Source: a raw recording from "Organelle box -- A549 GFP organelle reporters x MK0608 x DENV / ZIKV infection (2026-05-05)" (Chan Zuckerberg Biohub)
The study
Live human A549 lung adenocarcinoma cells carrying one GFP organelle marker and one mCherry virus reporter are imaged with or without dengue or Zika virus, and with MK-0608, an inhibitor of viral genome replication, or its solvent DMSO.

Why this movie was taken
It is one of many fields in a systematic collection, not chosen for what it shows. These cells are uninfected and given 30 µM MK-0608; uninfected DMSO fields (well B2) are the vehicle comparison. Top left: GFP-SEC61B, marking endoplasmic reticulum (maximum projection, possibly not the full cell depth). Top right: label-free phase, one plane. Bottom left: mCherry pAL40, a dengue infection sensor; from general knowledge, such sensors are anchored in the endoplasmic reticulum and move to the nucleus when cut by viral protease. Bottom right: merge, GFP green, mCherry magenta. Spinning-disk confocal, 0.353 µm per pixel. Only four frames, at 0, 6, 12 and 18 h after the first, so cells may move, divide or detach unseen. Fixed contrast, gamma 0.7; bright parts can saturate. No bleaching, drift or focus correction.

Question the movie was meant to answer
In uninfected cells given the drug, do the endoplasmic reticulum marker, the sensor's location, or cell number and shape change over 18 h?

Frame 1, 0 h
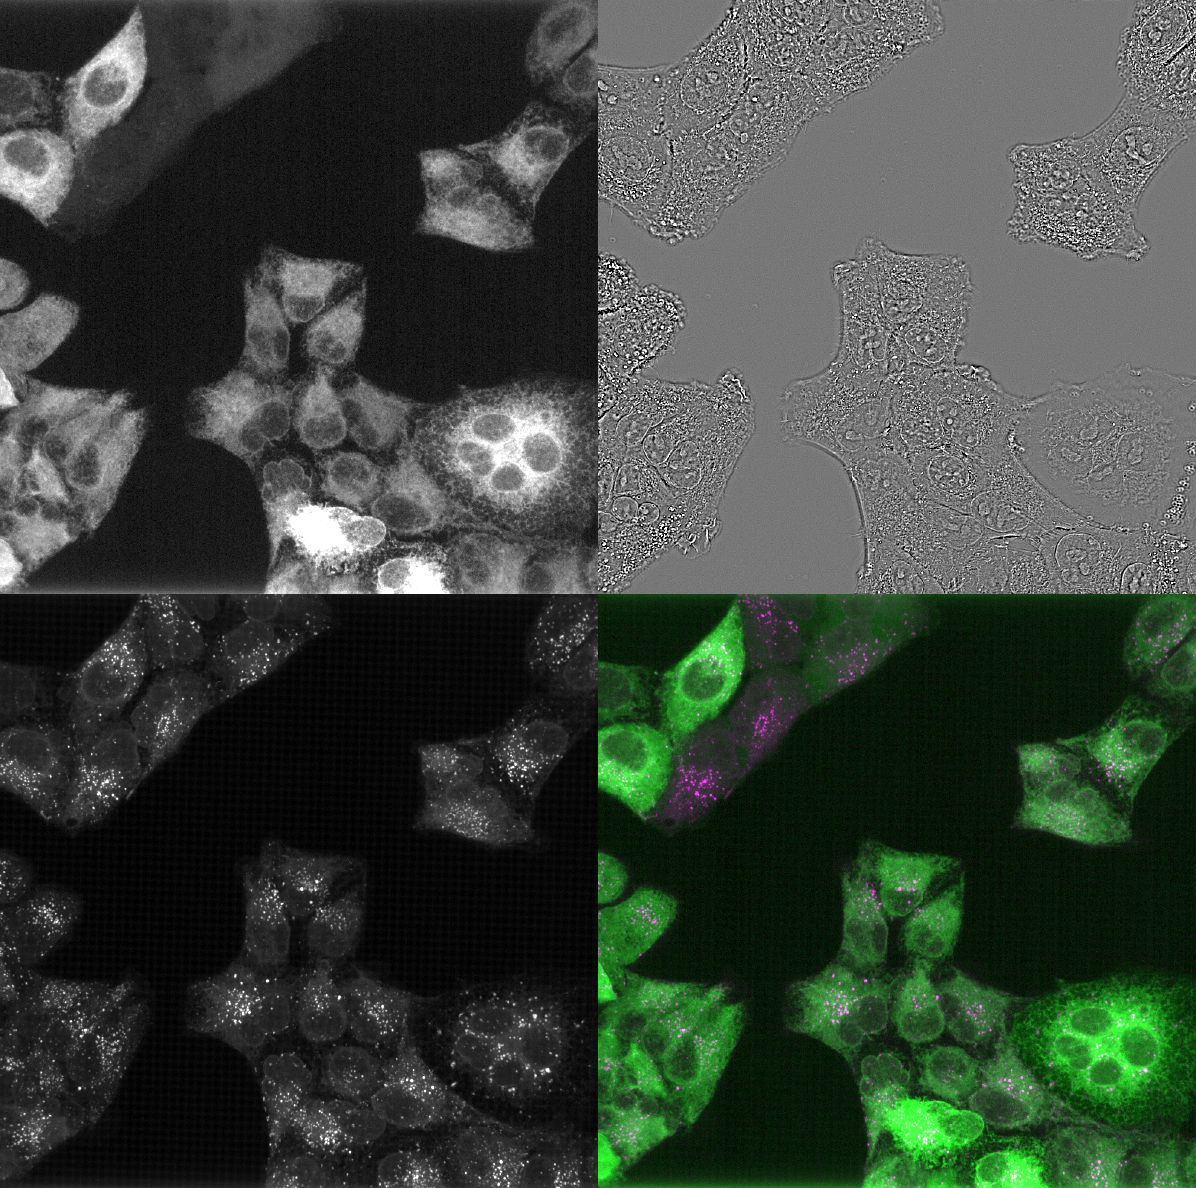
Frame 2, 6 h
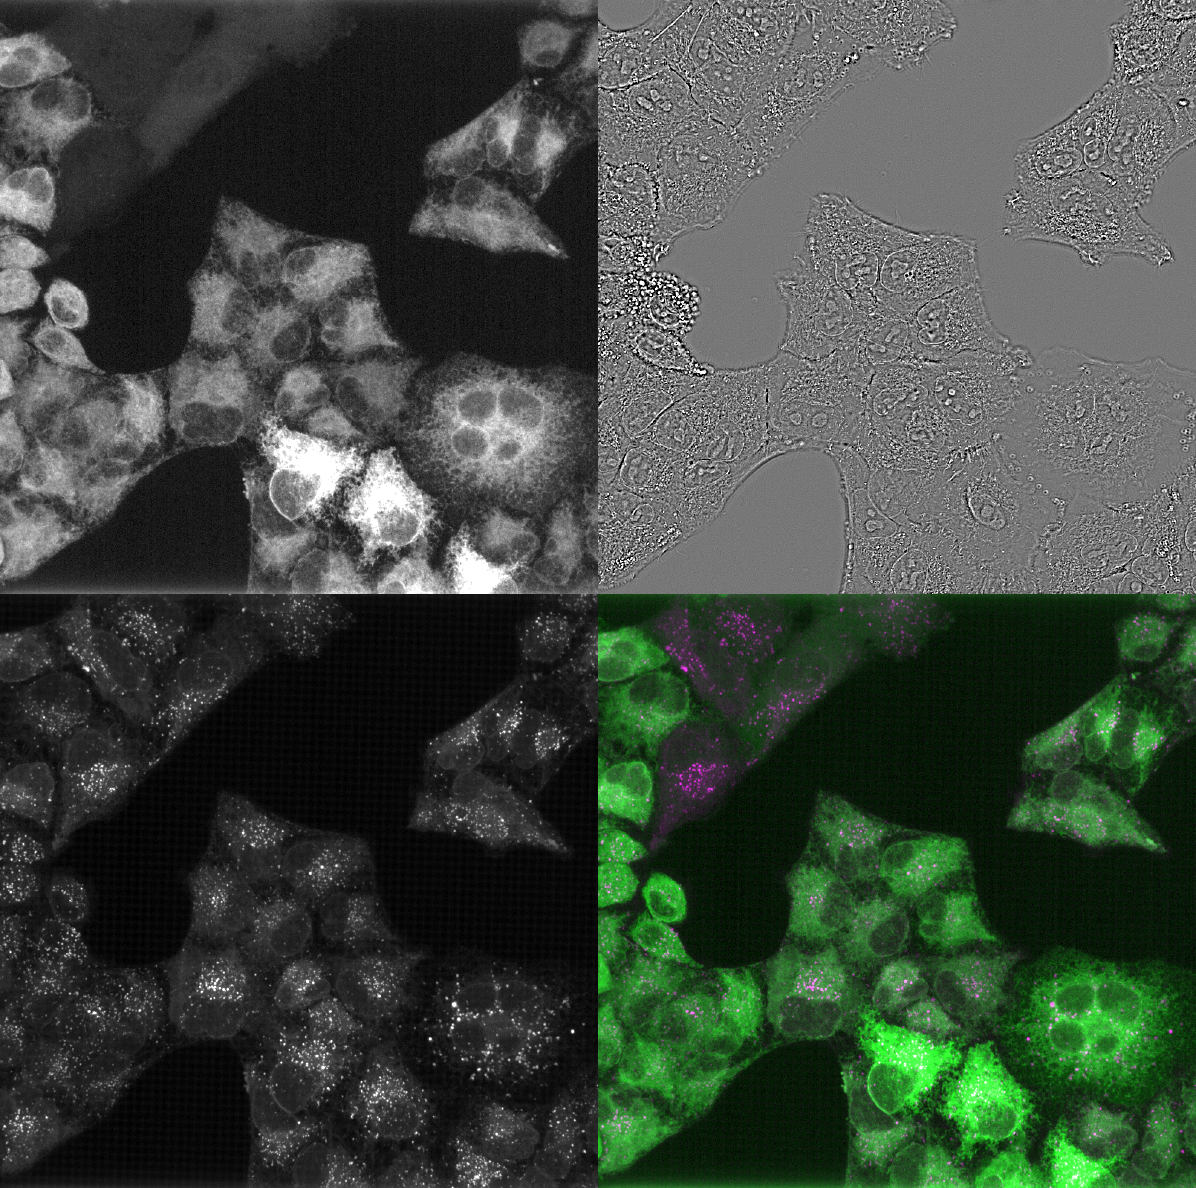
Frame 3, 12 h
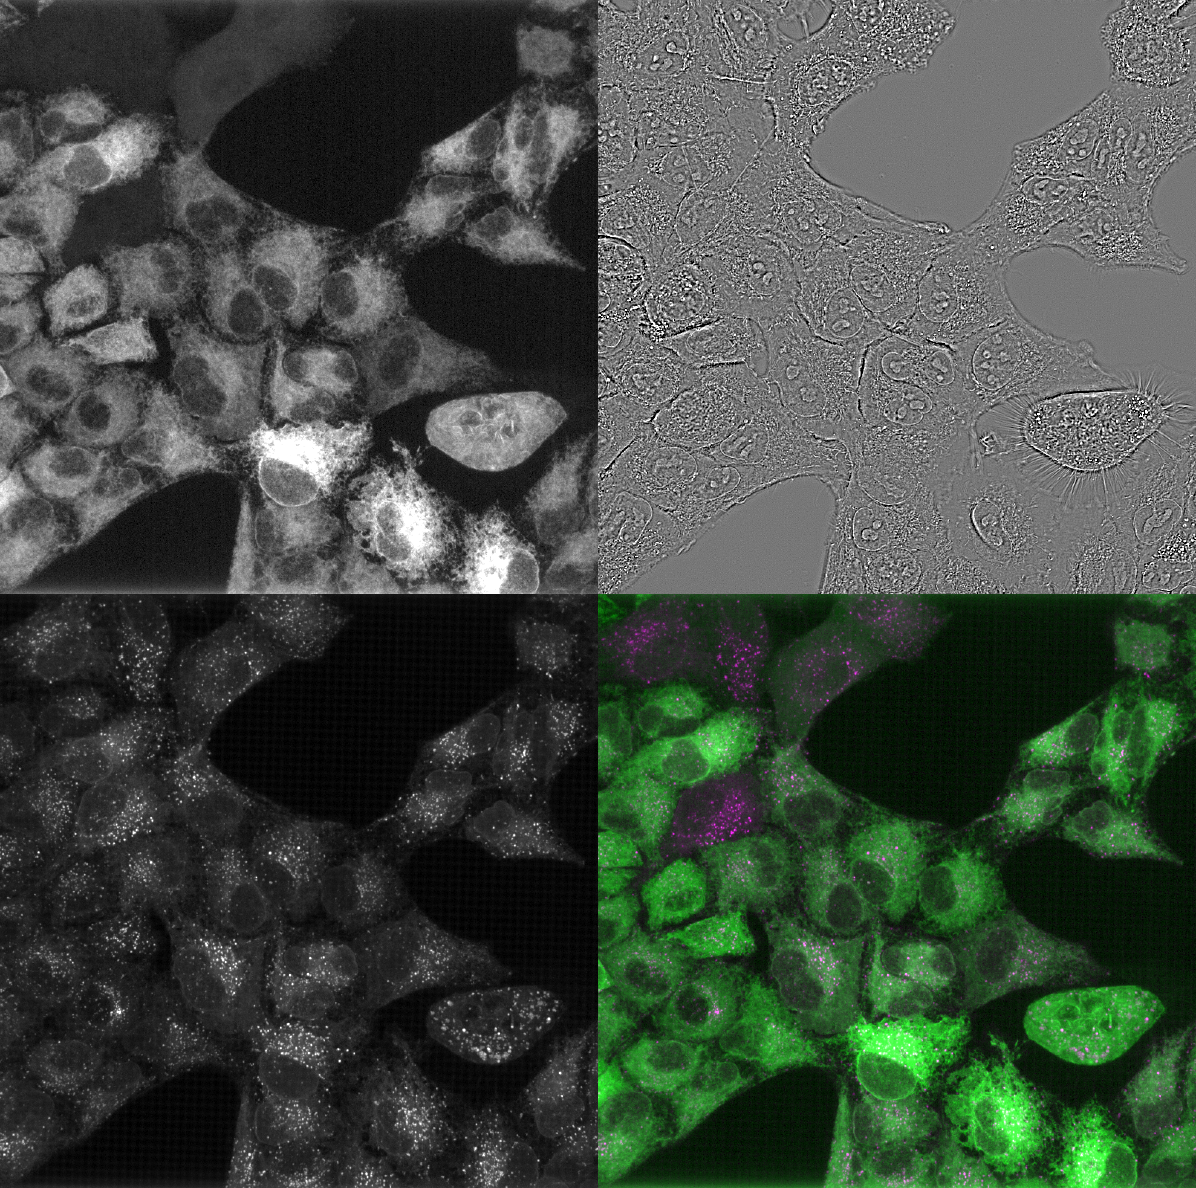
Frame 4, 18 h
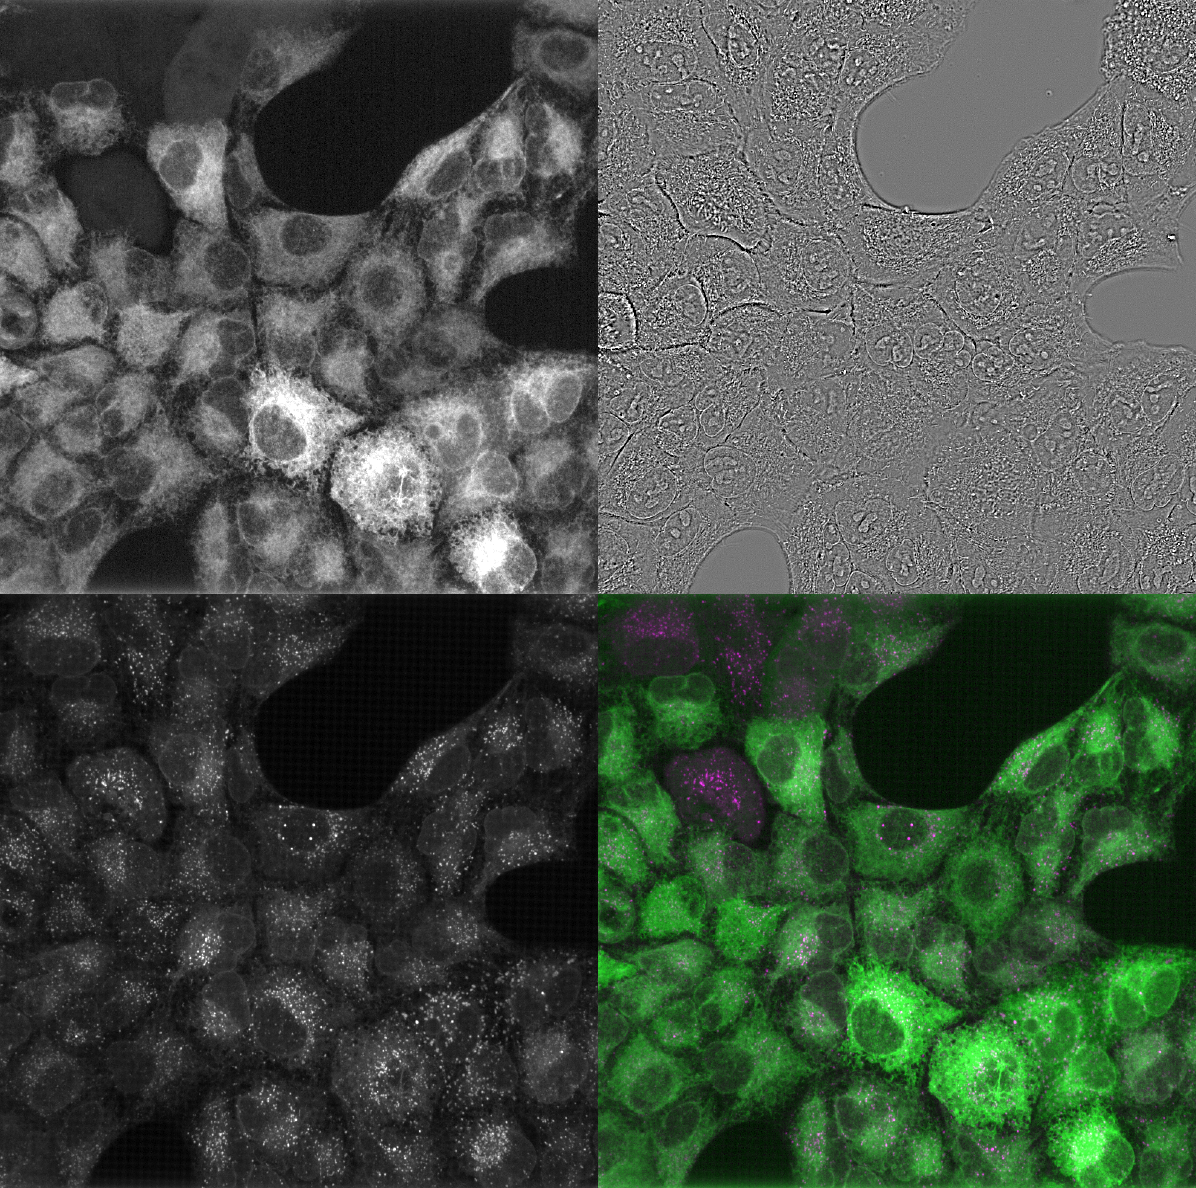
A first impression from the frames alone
A giant cell with at least four nuclei compacts and loses its nuclear outlines, then is replaced by flat cells with several unequal nuclei. Seen: four round SEC61B-lined nuclei in a widely spread cell at 0 and 6 h; at 12 h a compact oval on retraction fibres, with irregular dark pockets crossed by ER strands; at 18 h flat, fairly bright cells with at least four lined nuclei, including a small one beside a large one. Known: adherent cells leave retraction fibres as they round for mitosis, and ER is excluded from the spindle and chromosomes. Inference: all nuclei entered mitosis together, followed by multipolar division or by slippage and re-spreading. The outcome matters because drug-independent polyploid division would generate aneuploid cells. Death with replacement by neighbours is not excluded.

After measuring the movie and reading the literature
Four-nucleus cancer cell appears to enter mitosis and survive
One giant lung cancer cell with four nuclei pulled in and lost its nuclear outlines in a way that looks like cell division, and six hours later flat cells with five unequal nuclei lay in its place, an event others have already filmed in similar cancer cells.

First, what could not be tested. There is no DNA, tubulin or membrane label, and frames are 6 h apart. Envelope breakdown, spindle poles, cytokinesis and lineage are therefore inferred, in one cell of one field (n = 1).

What is seen is clear. At 0 and 6 h a very flat cell of about 2800 µm2 has four SEC61B-lined nuclei with nucleoli. At 12 h it is a compact oval of about 990 µm2 on retraction fibres; nuclear outlines and nucleoli are gone in phase, and the ER shows small irregular dark pockets crossed by bright strands. At 18 h three flat territories with five lined nuclei, one notched and one micronucleus-sized, lie in its place. The observation stands.

Mitosis is the best reading. Three other cells show similar strand-crossed pockets, and mitotic cells in drug and DMSO fields share the smooth ER and dark centre. A dying, blebbed cell looks different. But the numbers are not decisive. Rim contrast failed to separate pockets from nuclei. Measured identically, dark area fell only from about 210 to 92 µm2, and its share of the cell, 11%, is lower than in three mitotic controls, 17-29%. The GFP picture is a projection and the oval is thicker, so projection could fill in dark regions and could by itself weaken nuclear outlines in GFP; phase is a separate single plane and also lacks nuclei there, though they could be out of plane.

Survival in place is likely. The three territories have mean GFP of 0.39-0.44, like the oval (0.42), a level found in only 4% of cell area elsewhere and 8-10% nearby. Against this, summed nuclear area rose from 430 to 732 µm2, mCherry spots fit only one of three territories, and total GFP is not conserved. An immigrant cell among the three is possible. Division into two or more cells is favoured at about 0.6; return to a single multinucleate cell is not excluded. "All nuclei entered together" means only within one 6 h window.

Nothing links this to the drug: the cell was already multinucleate at the first frame, and 0 of 5 other fields showed the same event, too few to compare drug with DMSO.

The record is silent. The literature is not: multinucleated lung cancer cells, in a study that included A549, are a known source of multipolar mitoses with surviving or re-fusing progeny, and a multinucleated cell splitting into three that became two, and another into four that became one, were filmed. GFP-Sec61beta exclusion from the spindle is also published. This is a real, attractive, already known event.

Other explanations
1. Slippage or failed cytokinesis leaving one multinucleate cell (about 0.25). For: unequal nuclei, micronucleus, unresolved borders, and the original cell was as wide as the new territories together. Against: GFP falls to 0.26 in the gap between them.
2. Death or detachment with neighbours moving in (about 0.08). For: 6 h gap, closing wound, excess nuclear area, weak spot match. Against: no blebs or debris, uncommon GFP level shared by all three. Neighbours were tallied by eye, not tracked.
3. Interphase contraction with nuclei masked by projection (about 0.06). For: projection through a thicker cell fills in nuclei, and neither GFP metric excludes it. Against: nuclear outlines and nucleoli also absent from phase, which is a single plane (but they could lie out of plane); strands match mitotic cells.
4. Mixed origin: two territories are progeny, one immigrant. Compatible with the nuclear-area rise; not excluded.
5. Drug effect: untestable; cell was multinucleate in frame 1, n = 1.

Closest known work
Nearest: PMC12128980 (opened passages): live imaging of lung cancer lines including A549, CDK2 inhibitor versus vehicle; multinucleated cells are one of three origins of multipolar mitosis, with survival, death or progeny fusion. Same line and kind of event; differs by drug, marker and denser sampling.
PMC4891019 (opened): time-lapse of a multinucleated RPE-1 cell dividing into three that fused to two daughters, and a multinucleated LC-HK2 lung cancer cell dividing into four that fused back to one. Nearly the same sequence; differs by line and chrysotile.
PMC6721694 (opened): polyploid cells survive and divide bipolarly or multipolarly after heat stress; other lines.
PMC9066052 (opened): GFP-Sec61beta shows the mitotic ER exclusion zone and ER ensheathing of stray chromosomes, leading to micronuclei; not giant cells.
PMC6199859 (opened): staurosporine-induced polynucleate A549 giant cells; division resumes after washout, mechanism unresolved. It saw no significant polynucleated fraction in untreated cultures.
PMC2669054 (opened): multinucleated tumour cells are Ki-67 positive; multinucleation by failed cytokinesis.
PMC2289843, PMC13325660 (opened passages): multipolar segregation near random (abstract); spontaneous multipolar mitosis can give viable progeny.
Left as new: nothing of substance.

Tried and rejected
Rim contrast as a test of envelope loss: does not discriminate. Pocket area with one detector: only 2.3-fold fall, and oval below mitotic controls; weak. The interphase control in that call was outlined wrongly (missed the nucleus) and is void. mCherry spots as lineage mark: 1 of 3 territories. Integrated GFP as a conserved quantity: not conserved. Possible repeat in field_B_3_5 (several overlapping or lobed nuclei): no rounded frame. MK-0608 and cell division: search gave nothing relevant.

